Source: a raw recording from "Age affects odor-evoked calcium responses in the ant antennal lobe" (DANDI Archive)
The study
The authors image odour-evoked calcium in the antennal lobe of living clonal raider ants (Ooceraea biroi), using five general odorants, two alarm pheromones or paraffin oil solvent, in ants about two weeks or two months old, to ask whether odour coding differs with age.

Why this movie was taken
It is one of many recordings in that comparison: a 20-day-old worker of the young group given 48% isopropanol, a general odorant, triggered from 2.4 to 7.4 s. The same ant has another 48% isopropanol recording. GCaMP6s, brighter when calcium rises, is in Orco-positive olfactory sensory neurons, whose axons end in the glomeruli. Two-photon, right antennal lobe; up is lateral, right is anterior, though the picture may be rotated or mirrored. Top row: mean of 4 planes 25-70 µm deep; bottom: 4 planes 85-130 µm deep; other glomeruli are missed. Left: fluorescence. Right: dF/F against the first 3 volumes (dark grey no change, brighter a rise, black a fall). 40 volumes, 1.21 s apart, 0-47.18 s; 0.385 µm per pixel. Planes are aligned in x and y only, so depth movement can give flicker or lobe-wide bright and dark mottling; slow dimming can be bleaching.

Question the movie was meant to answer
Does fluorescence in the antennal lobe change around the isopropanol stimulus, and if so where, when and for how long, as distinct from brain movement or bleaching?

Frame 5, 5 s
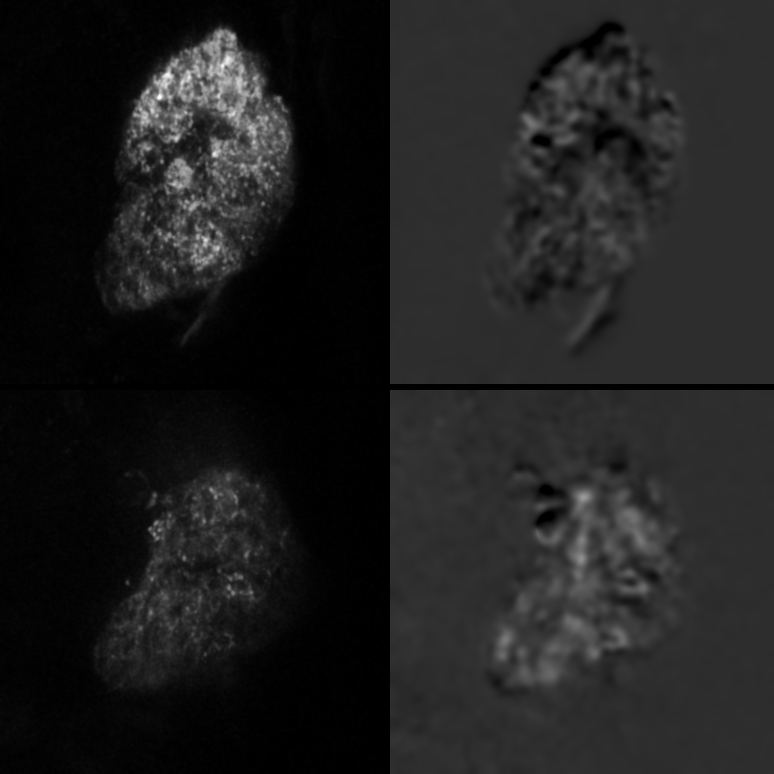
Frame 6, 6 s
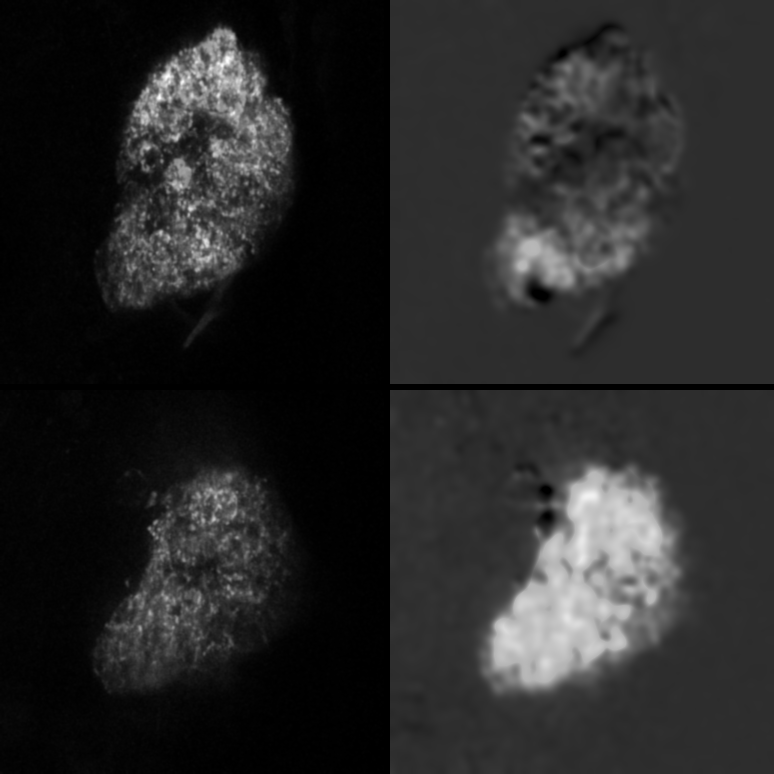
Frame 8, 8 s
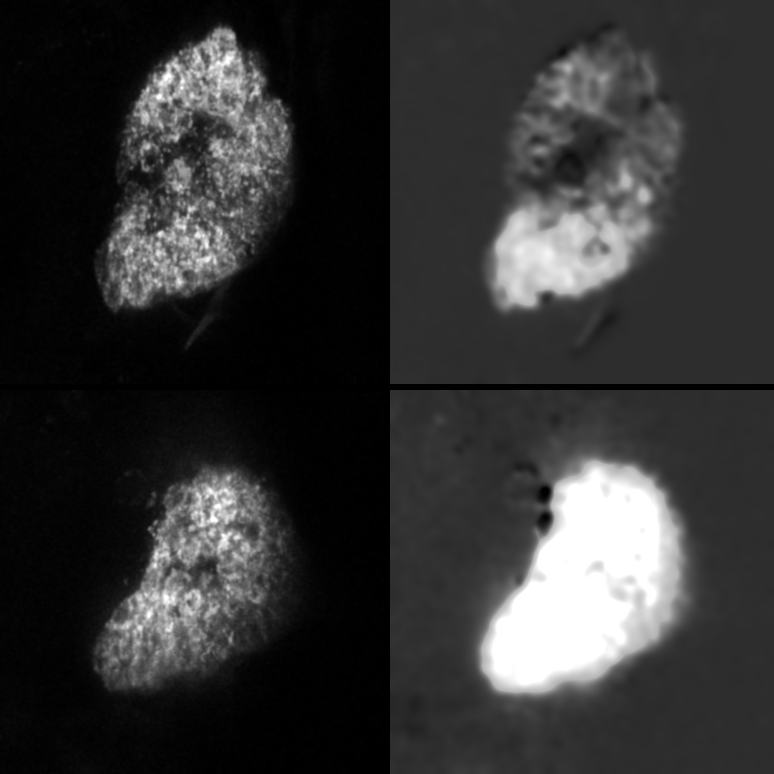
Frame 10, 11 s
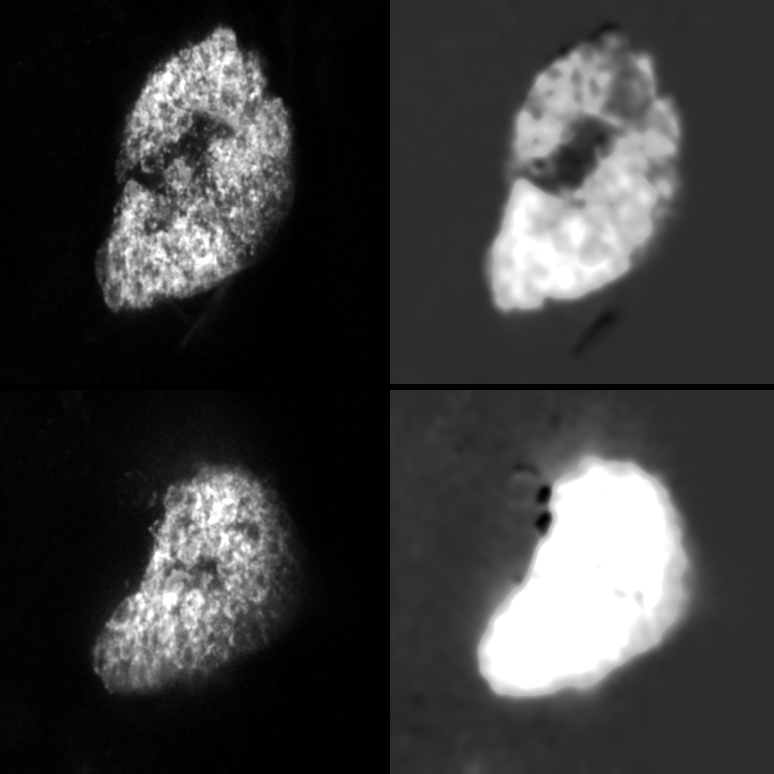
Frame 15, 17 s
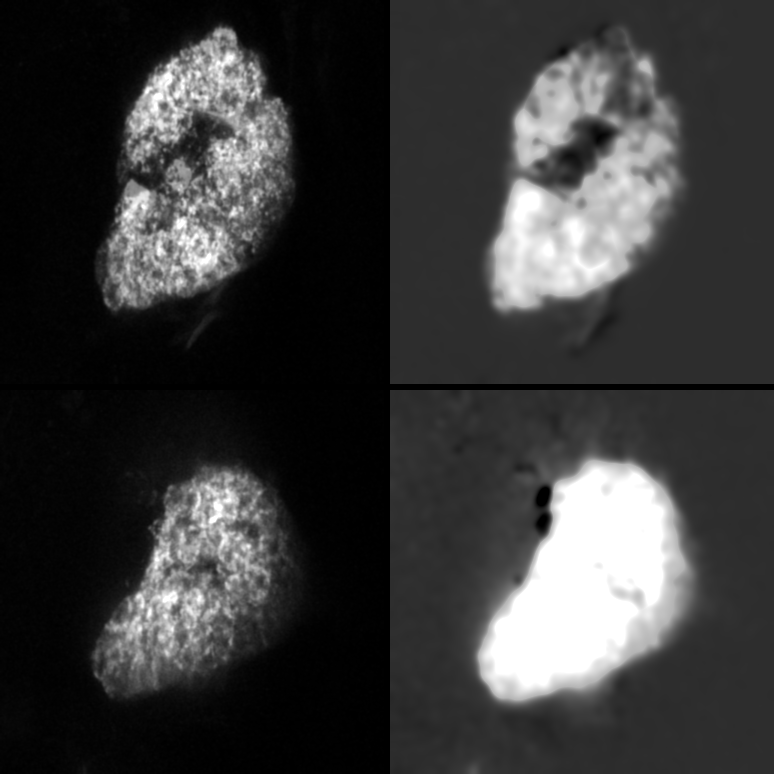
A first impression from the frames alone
Recruitment advances through the lobe as a possible spreading front. Frames: the deep lobe rises first. The shallow end away from the tip then lights up at 6 s and fills by 8 s, and the flanks and wedge brighten by 10-11 s, so the active area extends toward the tip over several volumes. Established knowledge: spreading depolarisation in locust ganglia travels at about 40 µm/s [PMC2137934]. Inference: the base-to-flank delay of one to two volumes over some 50 µm is compatible with such a wave in sensory neuropil, which would be a tissue excitability event and not an odour code. Glomeruli with different receptor latencies could produce a similar order.

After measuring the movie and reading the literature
Ordered ant odour response, no steady wave
In three recordings of one young ant, strong odours lit up the deep part and one end of the smell centre first and the rest 1-4 seconds later, but the delay did not keep growing with distance as a steadily travelling wave would require.

The first reader saw activity extend from the deep lobe and the shallow base towards the tip, and suggested a spreading front. The order is real in 3 of 3 recordings of this ant. A steady front near 40 um/s is not supported.

What is missing comes first: no raw planes, glomerular outlines, odour sensor or potassium signal, and one volume per 1.21 s. The cause is therefore untested.

In the main movie dF/F at frame 6 is 0.90 deep and 0.14 shallow, and median half-maximum is 7.8 s and 9.0 s. Along the shallow lobe the base crosses 10% at 5.1 s and the middle at 7.4 s. A strip outside the lobe shows no step, and fine structure stays correlated at 0.94-0.98 through the late shallow rise. The averaging of four planes could still turn a depth difference into an apparent lead at the base.

A front should arrive later with distance. The three tipward bins reach half-maximum at 9.3, 9.2 and 8.9 s. Late-step delay over the shallow tip half is -0.009, -0.001 and -0.015 s/um in the three recordings, each interval excluding the 0.025 expected at 40 um/s, and injected waves of that speed are recovered. Against this reading, the base half has a positive slope in 3 of 3, two of three deep tip halves are mildly positive, and a faster front would escape the test.

Two time courses mixed in different proportions fit shallow pixels well (median R2 0.95-0.97) and give most of the latency order (rho 0.79-0.89), though a residual gradient remains in the main movie. The shallow map repeats for isopropanol and 3-hexanone (rho 0.67-0.73), the main movie's deep map does not. Two other young ants lack the order, so it is 1 of 3 young ants. I infer that more sensitive inputs lie deep and at the base, and others join at a very high dose.

The late shallow step falls at 9.1, 13.9 and 10.3 s, after the 7.4 s trigger end. Because the first response already lags the trigger, only the 13.9 s case is clearly late, and variable odour at the antenna is an open explanation.

The paper reports very broad responses to both odours in young ants and averages frames 9-14; the text read gives no recruitment order, and its figures were unavailable. Locust spreading depression travels at 2.4 mm/min but is a potassium surge of about a minute. Recruitment with dose is known in honeybees, and coupling of ant sensory neurons at the antenna.

A decisive test is fast single-plane imaging across base and tip with an odour sensor at the antenna.

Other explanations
1) Spreading-depolarisation-like front near 40 um/s (about 7%). For: base-half shallow late-step slopes +0.046, +0.019, +0.011 s/um in 3 of 3; deep tip-half slopes positive in 2 of 3 (+0.008, +0.012). Against: shallow tip-half slopes -0.009, -0.001, -0.015, each CI excluding 0.025; deep base half -0.022 in 3-hexanone; injected 40 um/s waves recovered. The locust surge travels 2.4 mm/min (40 um/s), measured 0.4-0.6 mm apart, lasting about 64 s. A front faster than roughly 80-160 um/s, or one confined to the base, is not excluded. 2) Threshold-like shared excitation behind the late step (about 20%). For: shallow step at 9.1, 13.9 and 10.3 s although first onset is similar. Against: one ant; deep and shallow steps share a volume in 2 of 3, not in the main movie. 3) Variable arrival or clearance of odour (about 35% as trigger of the late step). First response lags the trigger by about 2 s, so odour could still be present at 9.1 s and perhaps 10.3 s; only the 13.9 s step is clearly late. No odour monitor is described; antennae were restrained. 4) Projection, depth motion or out-of-focus deep light (about 15% as the main cause of the apparent base lead). The shallow panel averages 4 planes over 45 um; if the base of that average contains the deep tissue group, it would look like a lateral lead. Base traces resemble deep ones. Against a pure depth shift: both depth groups rise. 5) Within-volume timing: 60 um is 12 of 33 planes, about 0.4 s (inference), less than the 1.2 s deep-shallow difference and unable to make an in-plane lag within one plane. Ranges overlap: 2 and 3 concern the trigger, not the order.

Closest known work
Nearest: PMC11265976 (opened): same data, same broad activation in young ants; what is left as new is the order within it, in one ant. PMC2137934 (passages opened): propagating K+ surges in locust ganglion, 2.4 mm/min; same speed scale as suggested, but stress-, toxin- or potassium-induced, no odour, no sensory axons. PMC3474990 (passages opened): honeybee glomeruli are recruited as concentration rises, early recruits being stronger; same idea along dose, not time, and the authors say their resolution does not test temporal effects. PMC9940637 (passages opened): carpenter ant sensory neurons in one sensillum fire in synchrony, reduced by a gap junction blocker; at the antenna, milliseconds, other species. PMC13733831 (abstract only): synchronous spontaneous events in pupal ant sensory neurons. PMC5579280 (search abstract only): spreading depolarisation in cold locusts. PMC10334690, the lab's earlier imaging paper, is not in the open collection and was not checked.

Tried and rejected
Plane fits gave nominal speeds of 69 um/s shallow and 168 um/s deep with R2 0.17 and 0.07; not used as speeds. Whole-shallow late-step slope is positive in the main (0.011) and 3-hexanone (0.0105) movies and not different from zero in the repeat (0.0016); half-lobe fits show this comes from the base. Mask area (+36%) and centroid (about 12 um) changes follow uneven brightening and do not measure movement. The late-step detector is meaningless in 16044790 shallow, which has no late step; the old ant's half-maximum covers 13% of pixels and is noise. Deep latency maps do not repeat between the main movie and the other two (rho -0.01, 0.08). The two-component null uses the data's own means, and the injection uses a smooth template with low added noise, so both are favourable cases. A check failed and was rerun as a check.

